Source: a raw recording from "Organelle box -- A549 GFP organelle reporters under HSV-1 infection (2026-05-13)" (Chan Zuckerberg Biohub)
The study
The archive films live A549 human lung adenocarcinoma cells, each well carrying one GFP-tagged organelle marker, either uninfected or infected with mCherry-tagged herpes simplex virus 1 (HSV-1) at MOI 3.

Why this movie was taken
It is one of 9 uninfected control fields (well A2) for GOLGA2, a Golgi apparatus marker, to set beside 16 infected fields (well B2). Nobody chose it for what it shows. Top left: GFP-GOLGA2, a maximum projection that may not span the cells' whole depth. Top right: label-free phase, one plane, reconstructed from brightfield. Bottom left: the viral mCherry channel, one plane; no virus was added to this well. Bottom right: Hoechst (DNA), one plane. Spinning-disk confocal; 0.352 µm per pixel, each panel about 210 µm wide. Eight frames, 3 h apart, from 0 to 21 h after virus was added to the infected wells; cells can move, divide or detach unseen between frames. Fluorescence has fixed contrast and gamma 0.7, and the brightest parts can saturate. Bleaching, drift and focus are uncorrected. Fields of one well may overlap and are not independent replicates.

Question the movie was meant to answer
Without infection, what do the Golgi marker, the cells and their nuclei look like over 21 h, and does anything change?

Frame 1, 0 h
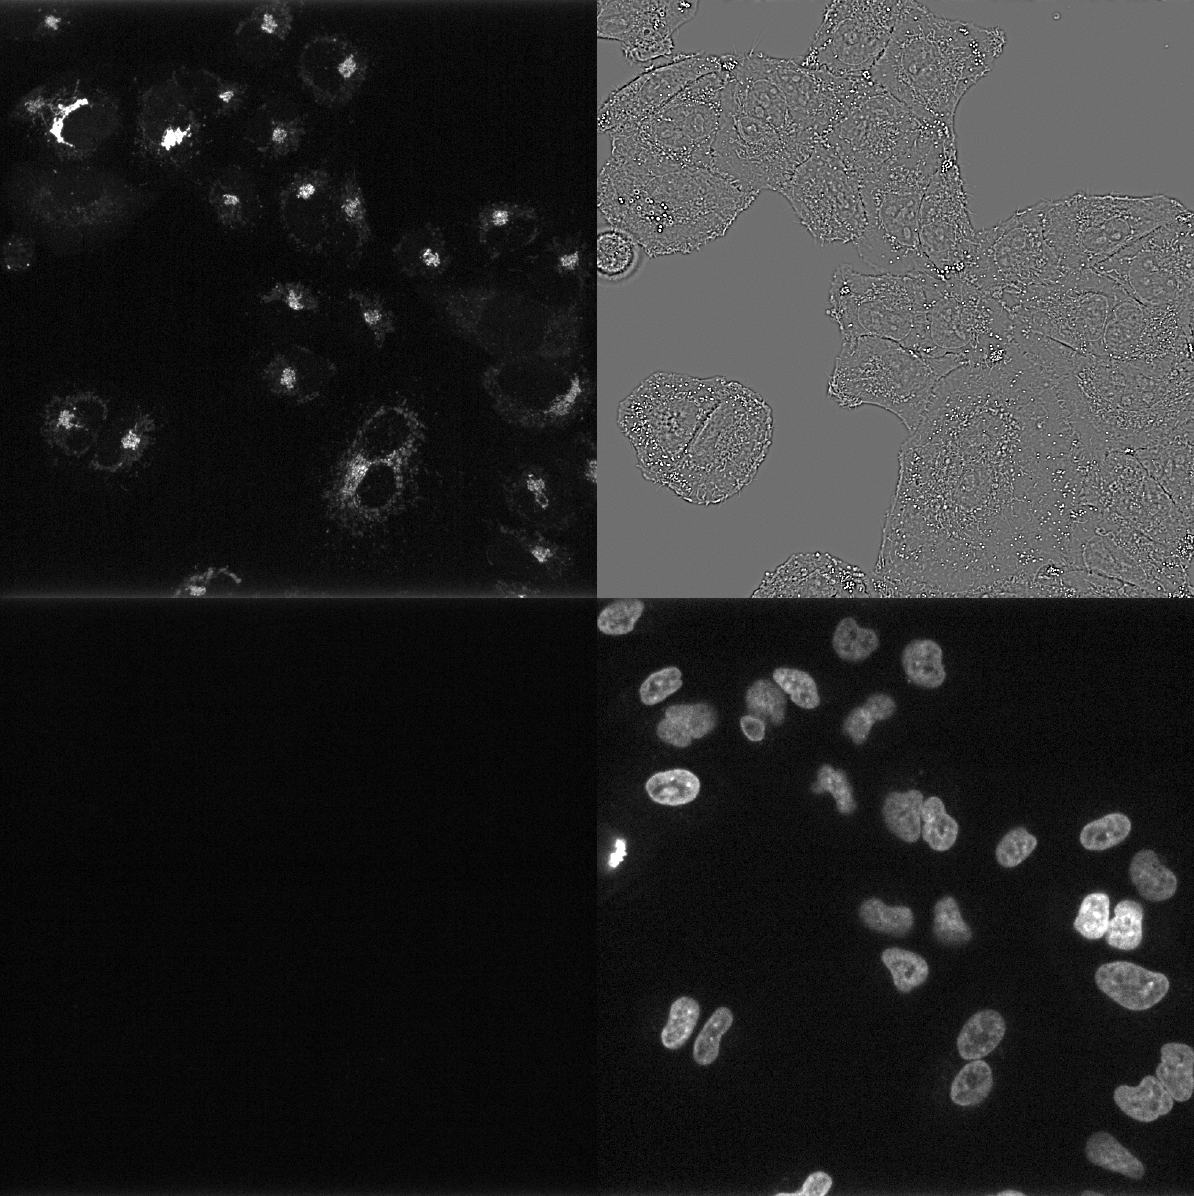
A549 cells are epithelial-like cancer cells that spread in cohesive islands, and here each tagged cell reports its Golgi through GOLGA2 (GM130), a cis-Golgi matrix protein that helps tether incoming vesicles and link cisternae into a ribbon. In interphase mammalian cells, dynein normally gathers that ribbon along microtubules near the centrosome; at mitotic entry it is dismantled, then rebuilt in the daughters. HSV-1 is known to disperse the Golgi (reviewed in PMC5572415), so these uninfected cells show how much Golgi shape varies without virus.

At 0 h the culture looks healthy and subconfluent: flat, spread cells keep their contacts beside open substrate, and the viral channel is blank, as expected. Most cells hold GOLGA2 in one compact cluster against the nucleus. Expression varies widely. Two cells are saturated, while two broad, flat cells, one of them apparently binucleate, show only a cytoplasmic haze with no cluster. A second, very large and apparently binucleate cell spreads its Golgi in a reticular, punctate pattern around both nuclei, so a scattered Golgi is not by itself a sign of infection. Nuclei vary in size, and some are lobed, with a small one beside a larger neighbour, plausibly reflecting this line's aneuploidy. At the left edge, a rounded cell with dense, compact DNA and only weak, dispersed GOLGA2 is probably in mitosis, though a dying cell could look similar.

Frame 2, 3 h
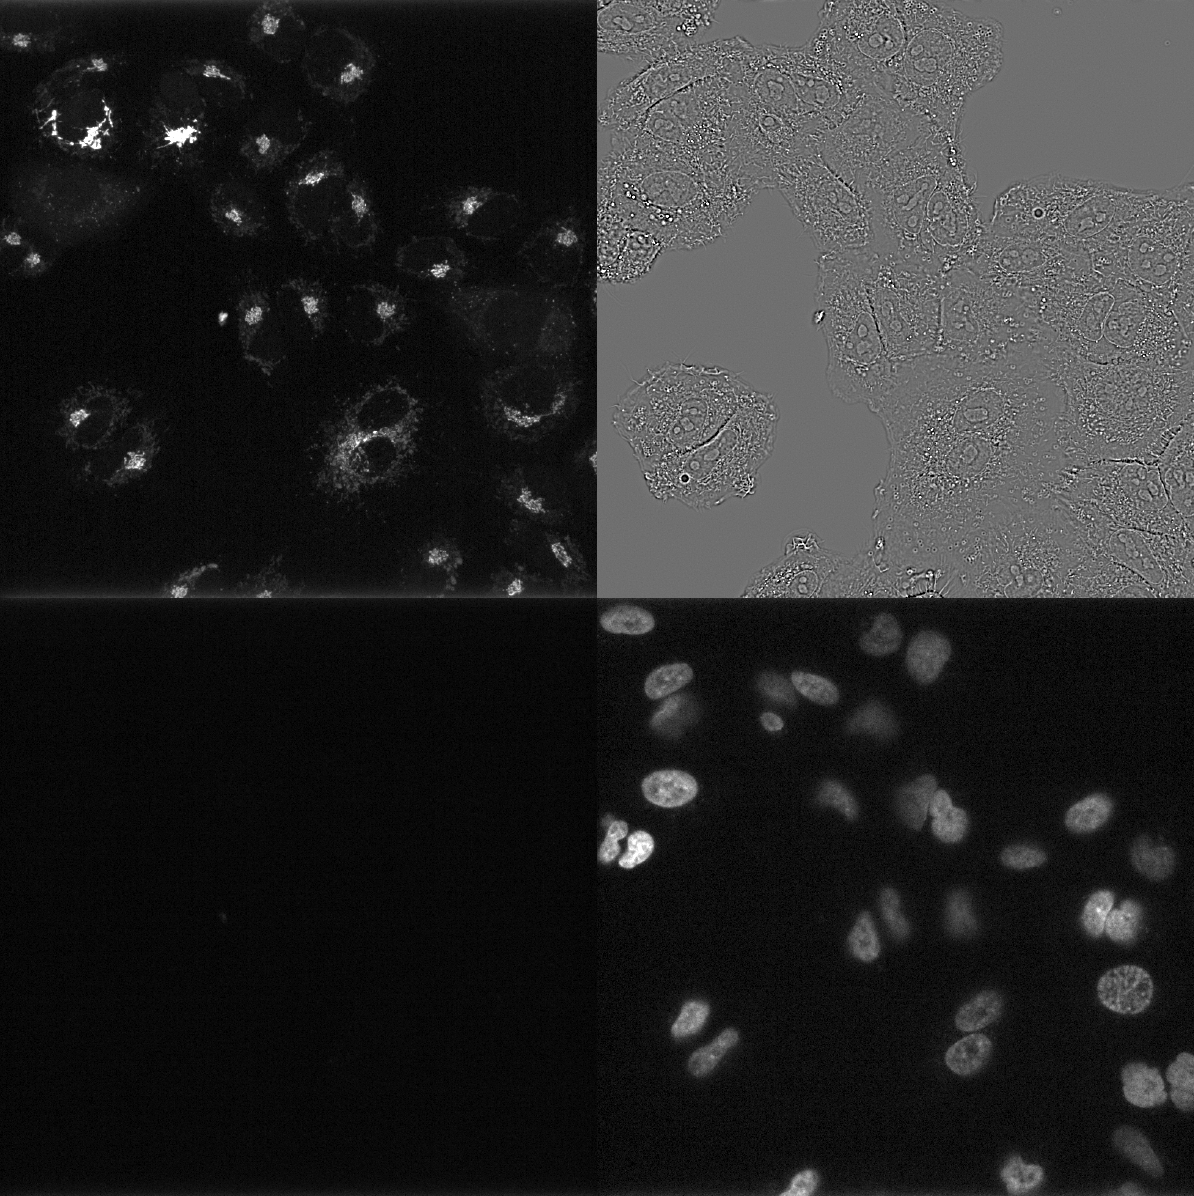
The probable mitosis at the left edge has gone to completion. Where the rounded cell with condensed DNA stood, two small, bright nuclei now lie side by side in reflattened cytoplasm, each paired with its own compact GOLGA2 cluster. That fits division rather than death, and shows the daughters gathering Golgi beside their nuclei within 3 h, presumably as vesicles fuse and dynein carries them inward on new microtubules.

Another cell may be entering mitosis: the large nucleus at the right has rounded and its chromatin has become coarsely granular, suggesting prophase, while its Golgi lies as a loose arc along the nucleus. The cell is still flat, so this remains tentative.

Elsewhere the Golgi stays juxtanuclear as cells shift within the island, although one bright ribbon now reaches farther around its nucleus. The binucleate cell keeps its dispersed pattern. Several other nuclei look fainter and blurred, probably from focus. The faint viral-channel speck matches extracellular debris, so it does not indicate infection.

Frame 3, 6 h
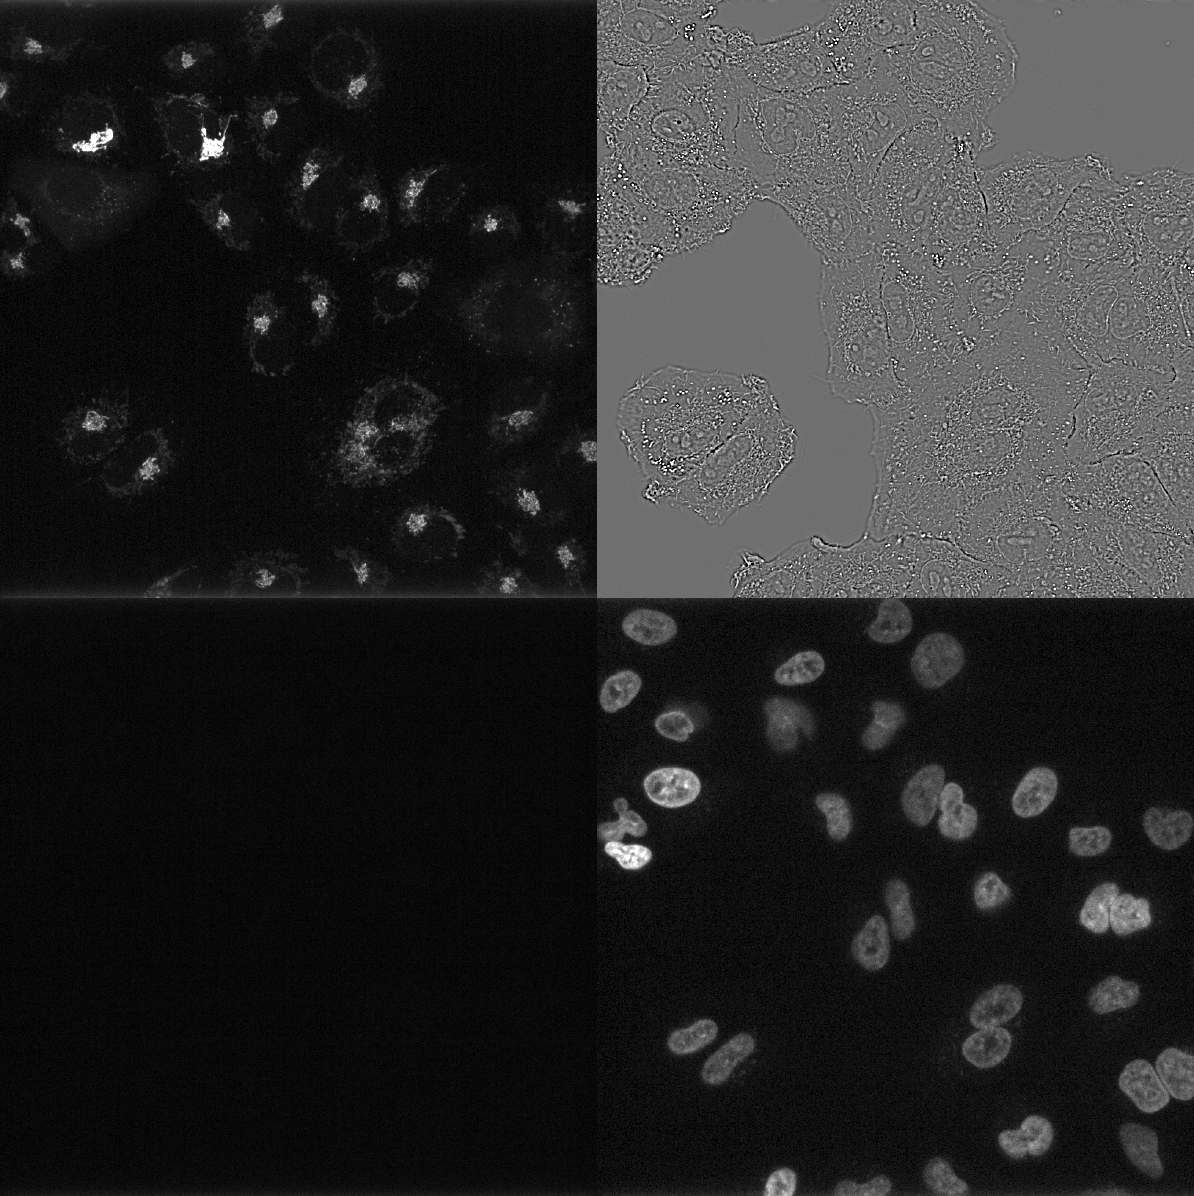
Uninfected cells keep remodelling the Golgi without fragmenting it. The bright ribbon that wrapped around its nucleus at 3 h has drawn back into a dense mass on one side, while its bright neighbour now sends thin GOLGA2-positive extensions along its nucleus. Golgi extent is therefore reversible within hours, probably through changing microtubule transport and movement of cell and nucleus. The binucleate cell goes the other way, its GOLGA2 spreading more evenly around both nuclei.

The cell with coarse, prophase-like chromatin has probably divided. In its place lies a smaller, irregular nucleus, about 190 µm² against 290 µm² at 3 h, with roughly half the Hoechst signal while nearby nuclei lost none. Its Golgi, a loose arc at 3 h, is now one compact cluster, as expected of a daughter that has regathered it. I cannot identify the sister, which may lie beyond the field edge or out of the plane, so the division is inferred.

At the left edge, both daughters keep separate Golgi clusters. The upper nucleus is now strongly lobed, perhaps from uneven reassembly or chromosome missegregation. Most nuclei are sharper, supporting focus as the cause of the earlier blur. Cells still migrate within the island, and the viral channel is blank.

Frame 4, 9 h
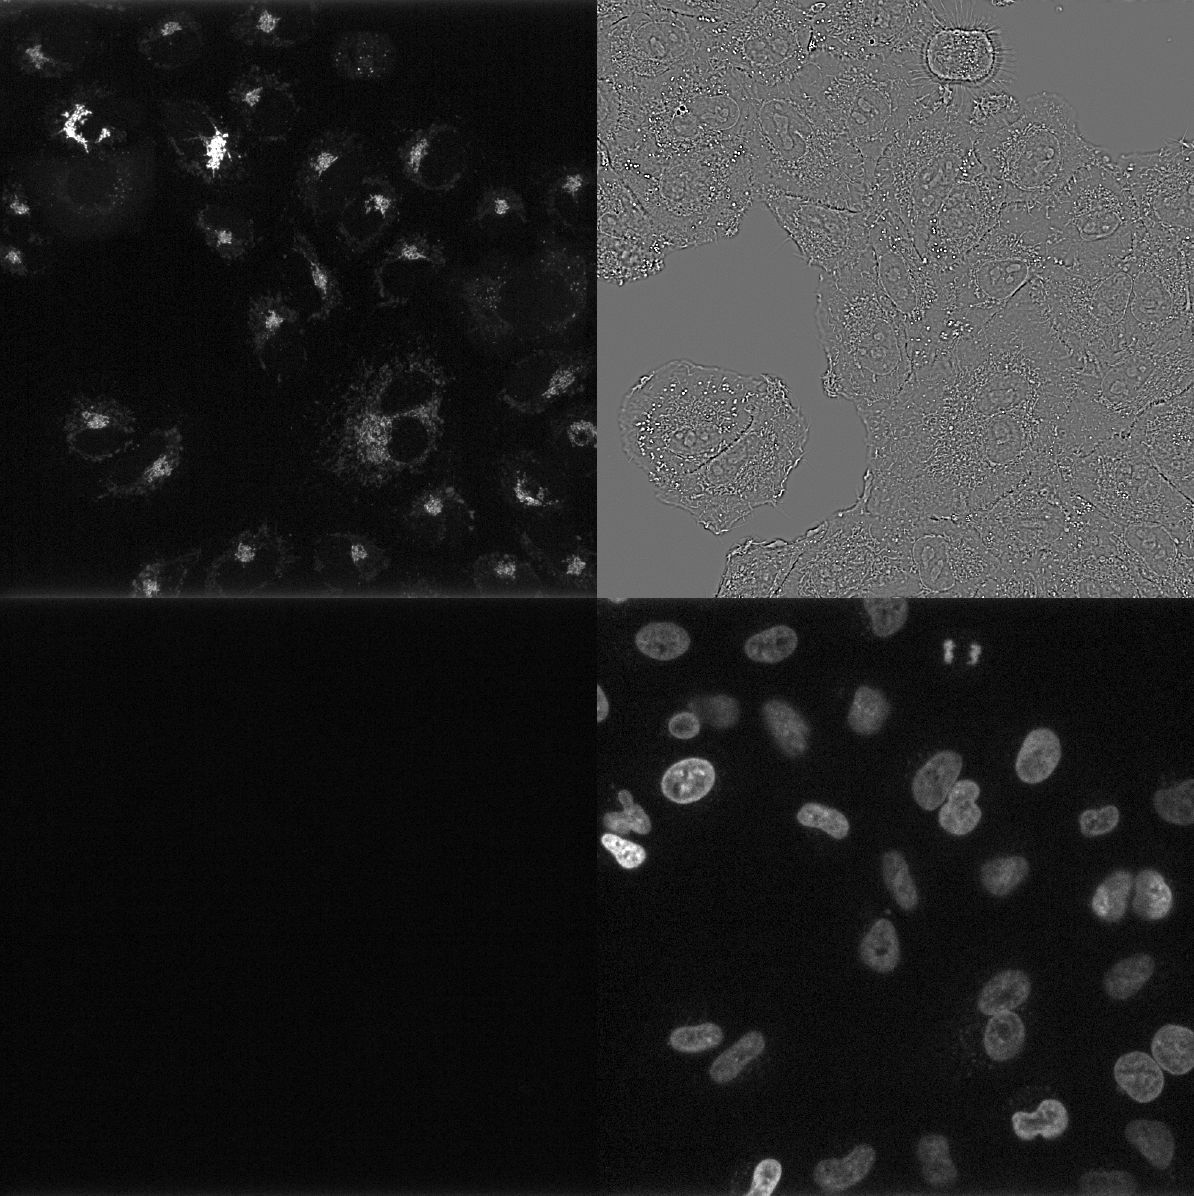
An uninfected cell has entered mitosis and dispersed its Golgi as part of the normal cycle. Beside the open substrate, the cell that probably held the large round nucleus and compact Golgi at 6 h is now in anaphase: two condensed chromatin plates lie parallel and well apart. The cell has rounded up, and fine retraction fibres still tether it to the surface it had covered. It shows no clear cleavage furrow yet. Its GOLGA2 is now scattered puncta in a faint haze. In other mammalian cells, CDK1 phosphorylates GM130, which favours importin-α binding over the vesicle tether p115 (PMC6754406); with vesicle fusion suppressed, the ribbon breaks into vesicles and fragments that both daughters inherit. That probably happened here.

Interphase Golgi keeps reversing: the bright mass that contracted by 6 h curves around its nucleus again, while its neighbour has pulled in its long extensions. The binucleate cell's network now reaches farther into the cytoplasm on one side. The viral channel remains blank.

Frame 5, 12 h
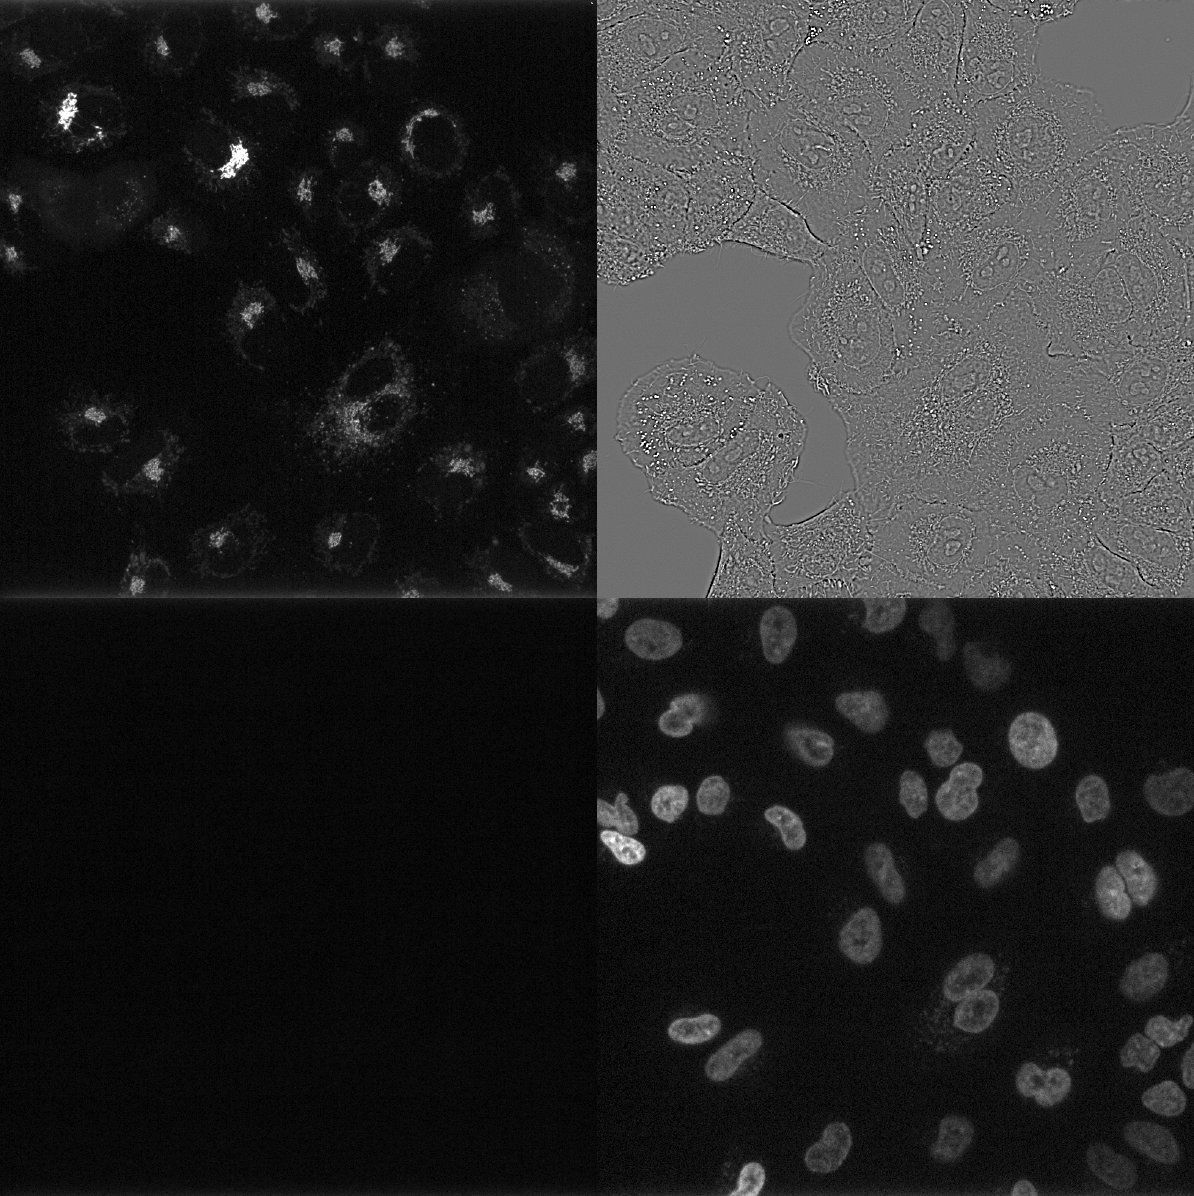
The culture is proliferating, and dividing cells rebuild compact Golgi within one interval. The anaphase cell has finished division: its daughters have reflattened, with faint interphase nuclei and separate juxtanuclear GOLGA2 clusters where there were scattered puncta. Mitotic dispersal was therefore reversible, probably through GM130 dephosphorylation, cisternal fusion and dynein-driven gathering.

Several divisions probably also passed unseen. Near the island's centre, one nucleus is replaced by two smaller ones, each with a Golgi cluster. At the right edge, four small nuclei and four clusters stand where two large round nuclei did, suggesting neighbours divided at similar times. The dim GOLGA2 cell with coarse chromatin at 9 h now seems to be two small nuclei still in weak haze, though cytokinesis is uncertain.

One interphase Golgi now rings its enlarged, rounder nucleus, possibly in G2, while the bright curved ribbon has contracted again. The isolated pair now touches cells spreading from below. The viral channel stays blank.

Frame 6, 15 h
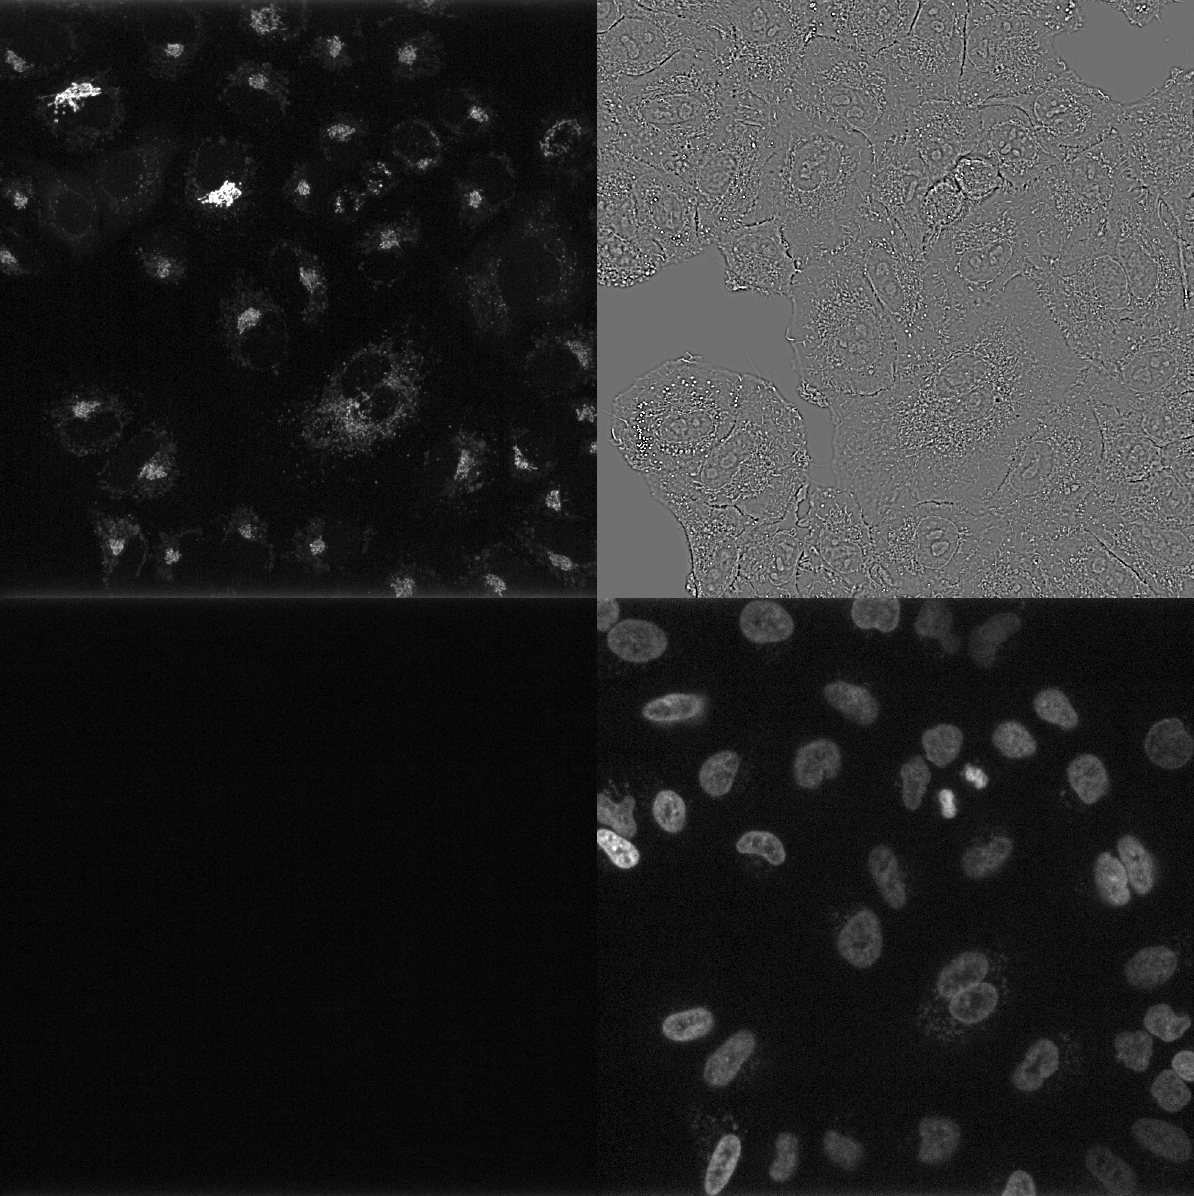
The uninfected cells keep cycling, and one division is caught at the point where the Golgi is being rebuilt. Near the island's centre, the cell with the bilobed nucleus and single compact Golgi at 12 h has become two rounded, closely apposed daughters with still-condensed chromatin. It is in late telophase or cytokinesis, though abscission cannot be judged. Each daughter holds several coarse GOLGA2 clumps, more gathered than the anaphase puncta at 9 h, probably because inherited vesicles and fragments are fusing as CDK1 activity falls.

The suspected G2 cell next to it has apparently divided: two smaller nuclei replace its large round one, one with a compact Golgi and the other with a Golgi still curved around it. Another pair probably arose at the lower margin. The dim cell's two nuclei have separated, each within its own GOLGA2 haze, supporting completed cytokinesis.

At the right edge, a cluster has opened into a beaded ring around an enlarged, round nucleus, the same state the G2 suspect showed before it divided. In RPE1 cells the ribbon spreads along the nuclear envelope in S phase and largely encircles the nucleus in G2 (PMC7290758), so this cell may be the next to divide. The binucleate cell's pattern persists and the viral channel is blank.

